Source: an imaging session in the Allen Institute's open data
# Deep in the visual cortex of a resting mouse, a drifting eye helps decide which cells answer a familiar picture

One neuron in this recording seems to change its mind. For part of the time it answers one photograph on 66% of flashes and never answers a second. At other times it answers the second on 67% of flashes and the first on only 2%. It switches back and forth with the position of the mouse's eye, which jumps sideways about once a minute and then slides slowly back.

Many of its neighbours also depend on the eye. After weeks of training on eight pictures, this patch of cortex still represents each one with a set of cells that changes when the gaze shifts by several degrees. Repetition, which usually weakens cortical responses, matters much less to its strongest cells. A second group of cells, active between the pictures, even grows stronger as a picture repeats.

## The circuit and the experiment

Primary visual cortex receives the retinal image by way of the thalamus. Each of its excitatory neurons responds to patterns within a limited part of the visual field, its receptive field. The 89 excitatory cells described here lay 375 micrometres below the surface, probably in upper layer 5 near the border with layer 4. Layer 5 collects input from the layers above and sends output to other cortical areas and to subcortical targets.

The cells carried the calcium indicator GCaMP6f and were imaged 31 times a second in an Allen Institute experiment. Calcium reports bursts of spikes better than single spikes, so a cell called silent may still fire a little. The cell bodies sit in neuropil, a mesh of axons and dendrites whose glow pools the activity of many neurons. That glow was subtracted from the cells and is treated as a signal of its own.

The mouse, a 132-day-old female, was head-fixed on a running disc. She had been trained to lick for water when a repeating picture changed, and had seen these eight pictures in 21 earlier sessions. This was her first passive session of this kind, with the spout withdrawn. For an hour, pictures flashed for 250 milliseconds with 500 milliseconds of grey between them. The picture changed 354 times, typically after 12 flashes, and 193 flashes were omitted. Five minutes of grey came before and after, followed by ten showings of a short film. She sat still through 92% of the sequence.

All measurements below come from this one session. Ranges in brackets are 95% confidence intervals.

## Two groups of cells take turns

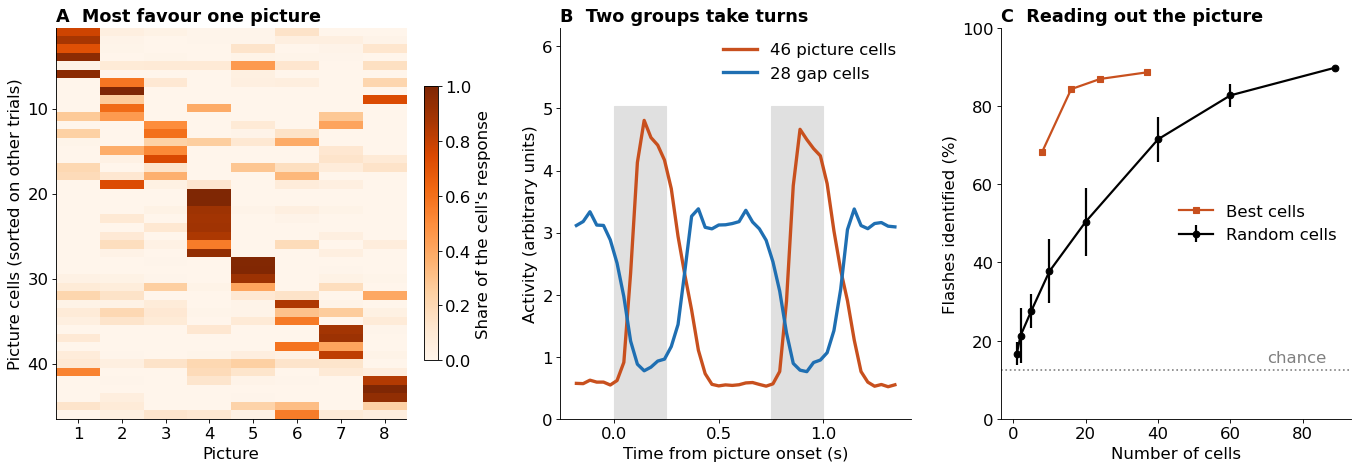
Of the 89 cells, 74 followed the rhythm of the flashes. Forty-six, called picture cells here, were most active during and just after a picture. Their activity rose about 80 milliseconds after its onset and peaked near 150 (panel B, where shading marks the pictures). The other 28, called gap cells, were most active in the grey between pictures. These are two ends of a continuum, but 69 of the 74 cells fell on the same side in separate halves of the trials.

Picture cells were highly selective (panel A). In 34 of the 46, no second picture reached half the response to the best one. Most also fired rarely. The median picture cell gave a detectable calcium transient on 8% of flashes of its preferred picture, while the 15 strongest did so on 25–66%. An average flash drew transients from just two of the 89 cells. The quiet cells were not simply blind: the film reliably drove 50 cells, including 10 of the 15 that did not follow the flashes.

Gap cells supplied 43% of all activity during the sequence. A picture cut their activity to under 30% of its level in the gap, and they recovered about 120 milliseconds after it disappeared. Seven of the eight pictures suppressed them as a group. The likely cause is broadly tuned inhibition, which only the few cells well matched to a picture can overcome.

The cells' fluorescence was enough to tell the pictures apart (panel C). A linear readout of all 89 cells identified 90% of flashes it had not been trained on, or 73% from detected transients alone, where chance is 12.5%. Ten random cells gave 38%, twenty gave 50% and forty gave 71%. Eight well-chosen cells, one per picture, gave 68%, and sixteen gave 84%. Most of the information therefore sits in a small minority.

## Eye position selects the responding cells

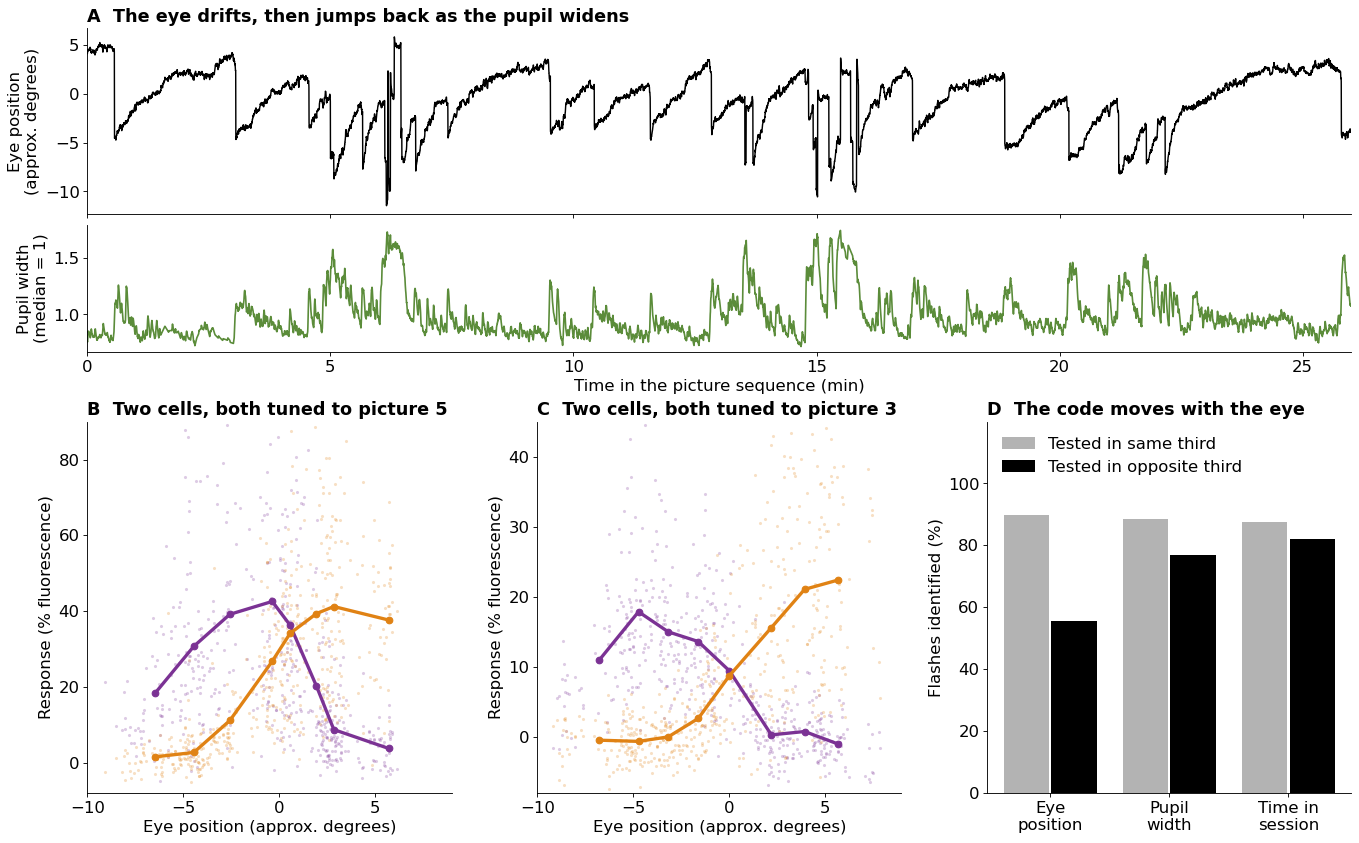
While the mouse sat still, her eye traced a sawtooth (panel A). It moved one way in a single jump, or saccade, and then drifted the other way for tens of seconds, slowing as if nearing a resting position. Of 71 saccades at rest, 59 went in the same direction, at a median interval of 53 seconds. They measured roughly 6 degrees. The pupil widened by a median of 14%, starting about 1.5 seconds before the jump. The eye's usual range was about 12 degrees. These angles are approximate, because they assume a typical eye size and camera scale.

Responses depended on horizontal eye position in 28 of the 46 picture cells, with 17 favouring one side and 11 the other. Among the 15 strongest cells, the median response differed eightfold between the two outer thirds of the eye's range, which lay about 8 degrees apart. Cells tuned to the same picture could hand over to each other as the eye drifted (panels B and C). In the median strong cell, eye position predicted 22% of the flash-to-flash variance in response. Shifts of the brain by a few micrometres predicted 11%, pupil width 6% and time in the session 2%.

The population code moved accordingly (panel D). A readout trained with the eye at one end of its range identified 90% of flashes there, but only 56% at the other end. It fell less between narrow and wide pupils, from 88% to 77%, and between the first and last thirds of the hour, from 87% to 82%. Once the picture was known, the cells also accounted for 46% of the variance in eye position.

Eye position was entangled with arousal and with the brain's shifts. With pupil width and time discounted, the readout still fell from 88% to 75% across eye positions. Discounting brain shifts as well, which halved the remaining difference in gaze, left a fall to 83%. The exact size of the eye's contribution is thus uncertain.

Three observations nonetheless point to the eye itself. Across 32 saccades made while one picture kept repeating, responses changed within seconds in line with each cell's position tuning (correlation 0.62). The strong cells' resting brightness differed by only about 1% between eye positions, which argues against a large change of focus. Most tellingly, at least four cells favoured one eye position for one picture and the opposite position for another. The neuron in the opening paragraph, orange in panel C, is one of them. Neither a change of focus nor a general change in excitability would do that to a single cell.

The probable mechanism is ordinary. A receptive field moves with the eye, and a shift of a few degrees brings a different edge or texture into it. A cell with a high threshold turns that modest change of input into an almost all-or-none change of output. These cells appear to report local features, even in very familiar pictures. Saccades in head-fixed mice are known to accompany attempted head turns (Zahler and colleagues, eLife, 2021), which may explain why eye, pupil and brain moved together.

## Arousal raises the gain

In the still mouse, picture cells responded 1.6 times as strongly in the widest quarter of pupil sizes as in the narrowest, or 1.3–1.4 times at matched eye positions. The two middle quarters gave only 1.05 and 1.13, so the gain appeared mainly at high arousal. Gap cells showed no such increase. Identification of the picture improved from 87% with the narrowest pupils to 94% with the widest.

Running, which covered only about 180 flashes in a few bouts, doubled the activity of picture cells and tripled that of gap cells. Yet identification fell to 82%, perhaps because the eye moved more.

At low arousal the tissue also rippled. Neuropil fluctuations at 3–5 cycles per second had twice the power with a narrow pupil as with a wide one, and 3.6 times the power seen during running. Familiar stimuli are known to evoke a rhythm near 5 cycles per second in this area (Gao and colleagues, Journal of Neuroscience, 2021). This may be the same rhythm, although a harmonic of the flash rate falls in the same band. Neuromodulators such as acetylcholine could both raise the gain and damp the ripple, but none was measured.

## The neuropil marks a change more clearly than the cell bodies

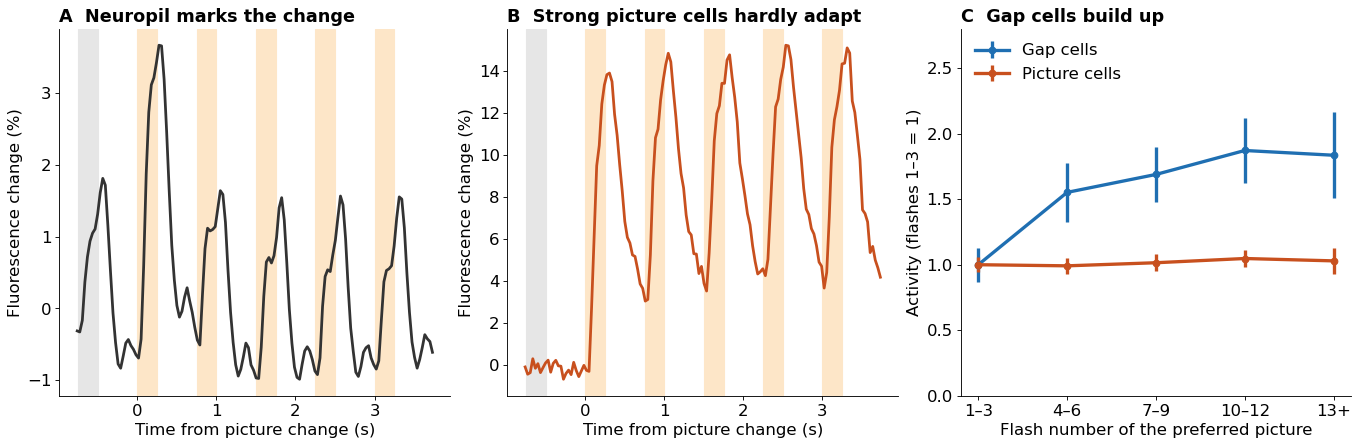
When the picture changed, the neuropil's fluorescence rose 2.3 times as much as on repeats (2.1–2.5). By the second flash it was back to normal (panel A, where orange bands mark the new picture). This held for all eight pictures and in the still mouse, with no reward on offer. It fits the finding that upper-layer cells adapt during this task, and that synapses which weaken with use could supply the memory needed to detect a change (Hu and colleagues, PLoS Computational Biology, 2021).

The deep cell bodies adapted less. On average, the 15 strong cells reached about the same peak on every flash of their preferred picture (panel B). Across all picture cells, fluorescence rose 1.4 times as much on the first such flash as on later ones, which started from leftover calcium. Allowing for that calcium gave 1.05 (0.94–1.18), against about 1.6 for the neuropil treated the same way. Only four cells clearly favoured the first flash, by factors of 1.4 to 1.7. What did grow at a change was the weak response to non-preferred pictures, by a factor of 1.7, or 1.4 without cells tuned to the picture that had just ended.

The Institute's own estimate of spiking, based on signals that here retain most of the neuropil, gives 1.9 for preferred pictures. The steady fluorescence peaks argue for the lower values, but electrical recording would be needed to settle it.

From a single flash, the neuropil ranked a change above a repeat 79% of the time, against 60% for a readout of all 89 cells, where chance is 50%. Comparing the pictures that the cells signalled on two successive flashes reached 94%, but that requires a memory.

One reading is that a new picture briefly excites many weakly tuned inputs, and that repetition prunes these away while the best-matched cells carry on. Alternatively, the neuropil's change signal may belong mostly to other neurons, such as upper-layer cells whose axons pass through this depth.

## Gap cells build up as a picture repeats

Gap cells were less selective than picture cells, but they were affected by which picture had just gone. The best picture accounted for a median 37% of a gap cell's activity, against 66% in picture cells. That activity grew with repetition (panel C above). From the ninth flash of the preferred picture onward, it was 1.9 times its level after the first three flashes (1.5–2.6). After other pictures the ratio was 1.2 (1.0–1.5). Picture cells stayed level over the same stretch, at 1.03.

Twenty-one of the 28 gap cells showed an increase. The build-up appeared in both halves of the hour, in the still mouse and when the eye was steady, and the pupil did not widen over these repeats. It was weaker when the pupil was wide, at 1.5 against 2.3.

The gaps therefore hold a faint trace of the recent past. Gap cells identified the preceding picture on 21% of trials, against 12.5% by chance. When a flash was omitted, they still reached 20% about a second after the last picture had vanished.

A guess is that these cells carry something like an afterimage. Several seconds of one picture would adapt the pathways it drives, so that plain grey then acts as a faint negative of it. Slowly weakening inhibition is another candidate. In other work, many cells in this area increased their gain over the course of a stimulus, under the control of particular inhibitory interneurons (Heintz and colleagues, Nature Communications, 2022).

## An omission looks like the start of rest

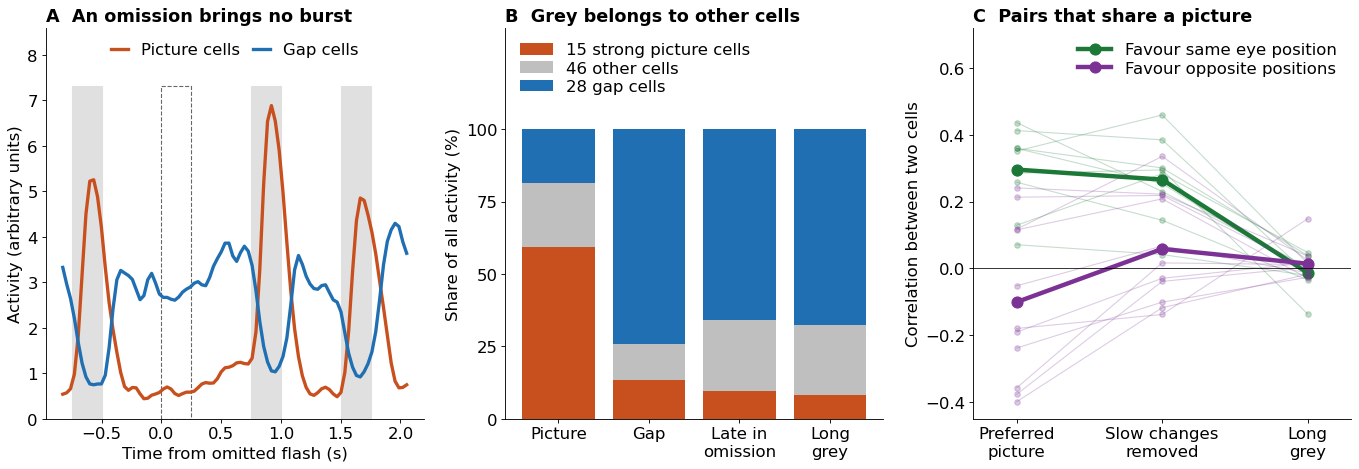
The population gave no burst at the moment a flash was due and failed to come (panel A, dashed box). Activity was 0.98 times its level just before. Gap cells simply continued, spared their usual suppression. Later in the lengthened grey, total activity rose to 1.3 times that of an ordinary gap (1.0–1.8), with a clear rise in eight cells. The returning picture then evoked 1.3 times the usual response (1.1–1.4), as expected if the circuit had recovered during the pause.

The cells active late in an omission were largely those active during the five-minute grey periods. The rank correlation with long grey across cells was 0.69, compared with 0.52 for ordinary gaps and 0.23 for picture responses. So the slow rise need not signal a violated expectation. The circuit may just be returning to its resting state. One class of upper-layer interneurons, the VIP cells, is known to be suppressed by familiar pictures and to ramp up during omissions (Garrett and colleagues, eLife, 2020). They could contribute by releasing these cells from inhibition.

That resting state was not quiet, but different cells were active in it (panel B). The 15 strong picture cells supplied 59% of activity during pictures and only 8% during long grey. Gap cells supplied 68% of the activity in long grey, and a single one of them supplied 31%. Total activity there was about 1.2 times the average during the picture sequence, or 0.9 without that cell. The pictures changed which cells were active far more than they changed the total.

## Cells vary together mainly in small, temporary groups

The average correlation between two cells' flash-to-flash fluctuations was at most 0.01. Subtracting the neuropil also removes widely shared activity, however, and a lighter subtraction gave 0.05.

Among the 20 strongest cells, pairs that preferred the same picture stood out (panel C above). Nine such pairs also favoured the same eye position, and their mean correlation was 0.30. Eleven pairs favoured opposite positions and averaged −0.10, with some as low as −0.40. Those negative values largely disappeared when each run of one picture was considered on its own, as expected if the slow drift of the eye produced them. The positive coupling survived, at 0.27, and joined cells up to 260 micrometres apart.

It fell to about 0.1 once fluctuations in neuropil, pupil and gaze were allowed for, and it vanished during other pictures and long grey, when these cells were nearly silent. Much of it therefore probably reflects a common input that matters when both cells are near threshold. Similarly tuned neurons are known to connect preferentially (Ding and colleagues, Nature, 2025), which could explain the remainder.

A different group appeared at rest. Soon after the sequence and a bout of running ended, five cells up to 230 micrometres apart fired repeated joint bursts for about a minute. Their mean correlation was 0.56 in that grey period and zero in the opening one. They shared no preferred picture, so this single episode does not look like the replay of one.

## What this session suggests

A neuron reading this patch of cortex would receive a sparse, steady report of the features now on the retina, alternating with activity from other cells that is shaped by the last several seconds. To notice a change reliably, it would have to compare one flash with the last. Some of what looked like unreliability in these cells was an orderly response to a picture that had moved on the retina.

One passive session cannot show whether depth, familiarity or the absence of a task accounts for the weak adaptation. It does suggest that recognising these pictures wherever the eye rests requires pooling cells. A readout trained across all eye positions did so, identifying 86–92% of flashes throughout the range.

